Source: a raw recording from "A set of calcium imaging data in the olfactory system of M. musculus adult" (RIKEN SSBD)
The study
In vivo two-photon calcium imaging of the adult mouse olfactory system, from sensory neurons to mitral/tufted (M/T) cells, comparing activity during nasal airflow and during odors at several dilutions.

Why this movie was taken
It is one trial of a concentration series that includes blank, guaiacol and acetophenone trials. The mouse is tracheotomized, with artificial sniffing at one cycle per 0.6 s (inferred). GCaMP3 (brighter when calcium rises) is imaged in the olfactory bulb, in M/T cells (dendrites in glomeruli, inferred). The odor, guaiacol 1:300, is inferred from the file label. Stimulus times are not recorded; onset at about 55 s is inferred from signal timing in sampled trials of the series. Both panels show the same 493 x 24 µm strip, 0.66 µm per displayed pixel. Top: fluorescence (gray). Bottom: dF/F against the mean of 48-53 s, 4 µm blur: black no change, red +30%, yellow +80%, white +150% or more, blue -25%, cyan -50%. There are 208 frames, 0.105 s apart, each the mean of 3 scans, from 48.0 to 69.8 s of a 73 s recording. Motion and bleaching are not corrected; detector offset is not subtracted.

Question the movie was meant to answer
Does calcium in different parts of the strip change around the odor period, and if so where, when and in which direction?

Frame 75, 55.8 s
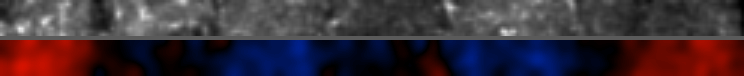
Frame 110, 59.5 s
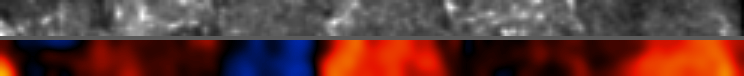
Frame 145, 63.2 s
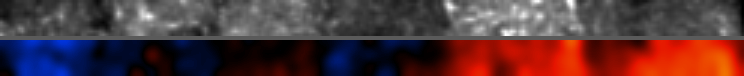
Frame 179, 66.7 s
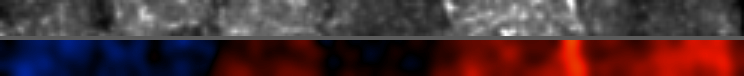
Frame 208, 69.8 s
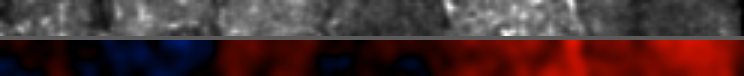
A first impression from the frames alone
At presumed odor offset the dim end gives one long surge without a visible sniff trough while the rest of the bulb changes pattern. The kymograph through the dim end shows distinct sniff bands during the response. From about 61.4 to 62.2 s it then shows an unusually long, strong plateau with no clear trough, although this lasts longer than one 0.6 s sniff. By 61.7 s the middle and end patches are already falling and the larger bright patch is rising; by 62.3 s the end patch is below its mean. Ordinary odor washout predicts decay, not renewed excitation of the guaiacol-responsive region. Earlier notes report a surge at this time in all guaiacol trials and a weaker one (about 20%) in the no-odor trial. A valve-linked airflow pulse acting on receptors that still hold odor is one explanation. Another is disinhibition of these tufts when the end and middle patches stop driving interneurons. These are inferences; valve times are not recorded.

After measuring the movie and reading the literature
Offset surge is probably an odor-delivery effect
When the odor apparently switches off, one region of the mouse olfactory bulb brightens for a sniff or two, but it also does so in the one trial without odor, so a puff or flow change from the delivery system is the likeliest cause, although this was not measured directly.

What caused this surge cannot be settled from these files: there is no valve, pressure, odor or sensory-axon record, and only one trial per condition. What is seen is as follows.

In guaiacol 1:300 the mitral/tufted tufts at the dim end brighten again at 61.37 s and stay high until about 62.1 s, while the middle and end patches fall over the next sniffs and the larger bright patch slowly rises. The surge is no taller than the early odor response. It is also not troughless: peaks at 61.64 and 61.97 s are separated by a shallow dip at 61.81 s in both panels. Motion, saturation and repeated frames do not explain it, and 0.105 s averaging is too short to fuse sniffs. The gray panel exaggerates dF/F about threefold, but the colour panel gives the same result.

In 5 of 5 trials, including the blank, the dim patch's increment at this event exceeds every comparison cycle. By z-score it is less clear: four comparison cycles match or beat it, and acetophenone is weak. The increment does not grow with guaiacol concentration, although an indicator ceiling might hide growth. The blank ran about 0.29 s later in its sniff cycle and its surge was later too, but this is a single contrast.

I therefore favour a delivery transient at the switch, a flow step or trace-chemical puff carried in by inhalation (about 70%, inferred). Against it, the distant end patch surges in only 2 of 5 trials, so selectivity must be assumed, and no flow change was measured. The near-fused shape in two trials remains unexplained: linear summation of two enlarged, regularly spaced sniff responses did not generally fill the trough in simulation, and in Gua300 the second drive came about 0.5 s after the first.

Disinhibition fits poorly. The surge begins while the middle patch is at a peak and the end patch is rising; with guaiacol 1:8100 the middle patch barely responds and the end patch rises; with acetophenone the end patch stays suppressed. It might still account for the larger bright patch's slow rise in two guaiacol trials.

The nearest opened paper, PMC3578271, reports offset responses in juxtaglomerular cells; PMC6397952 reports concentration-decrement responses in mitral/tufted cells with balanced flow. PMC3027679 shows that flow shapes bulb responses, but found no significant flow effect on the odor-free slow field rhythm. What is left as new is one patch's off-surge in one blank trial. The source paper was not found. Repeated blanks with pressure and photoionization traces, and sensory-axon imaging, would decide it.

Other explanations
Probabilities overlap: the first two are versions of, or additions to, the delivery explanation.
Airflow pulse on receptors still holding the test odor: about 30% as a contributor. Against as sole cause: the blank shows the surge. Residual odor may prolong the plateau in Gua300/Gua900; not tested.
Trace-odor puff at valve closure, even in the blank: about 30%. For: the dim patch responds to 1:8100, and the blank surge map correlates 0.85 with the guaiacol onset map, although it is a map of the same bright-dim strip. Against: file numbers put the blank before these guaiacol trials, but true order is unknown.
Disinhibition when the end and middle patches stop: about 10%. Against: the surge starts while the middle patch is at a peak and the end patch rising; in Gua8100 the middle patch is 0.03 and the end patch rises; in Acp900 the end patch stays near -0.65; in the blank it is still 0.46. It might explain the slow rise of the larger bright patch in 2 of 5 trials (Gua300, Gua900); not tested.
OFF response to odor removal: about 10%. Against: the blank.
Motion, focus, saturation, averaging: <3%.

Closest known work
Nearest: PMC3578271 (passages opened): mouse bulb two-photon calcium imaging with rises at odor offset, latency following odor duration; OFF in 3% of responding cells and 2% of responding glomerular regions. Same: calcium rise at offset. Differs: juxtaglomerular cells; here a patch also excited during odor, and the rise occurs in a blank. Left as new: only the blank-trial off-surge in one M/T patch, n=1.
PMC6397952 (passages opened): M/T cells signal concentration increments or decrements; flows and impedances equalized to minimise pressure transients. Same: M/T responses to a stimulus step. Differs: controlled flow, spikes.
PMC3027679 (passages opened): nasal flow rate reshapes rat bulbar odor responses; the authors attribute this to both pressure and odor stimulation. It also reports no significant flow effect on the odor-free slow LFP, which is against a simple flow account. Differs: steady flow levels, not a switch.
PMC8007577 (abstract only): respiration-locked activity attributed mainly to mechanosensitive sensory neurons; no odor offset.

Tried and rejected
Disinhibition by the middle or end patch: timing and the other trials do not fit. Sniff-pump glitch: neighbours stay rhythmic, with clock shifts of 0.073, 0.007 and 0.037 cycle in the three trials whose output was readable (Gua300, blank, Gua900). Motion, saturation, repeated frames. 'No trough': rejected in both panels. Went against me: my first account of the fused form, linear summation by slow GCaMP3, failed in simulation. Uninformative: pixel-map test of chemical against mechanical cause. Averaging: each frame is 0.105 s (3 scans), about six per sniff, so it cannot fuse 0.6 s cycles; the gray panel inflates dF/F about 3x but leaves z unchanged.

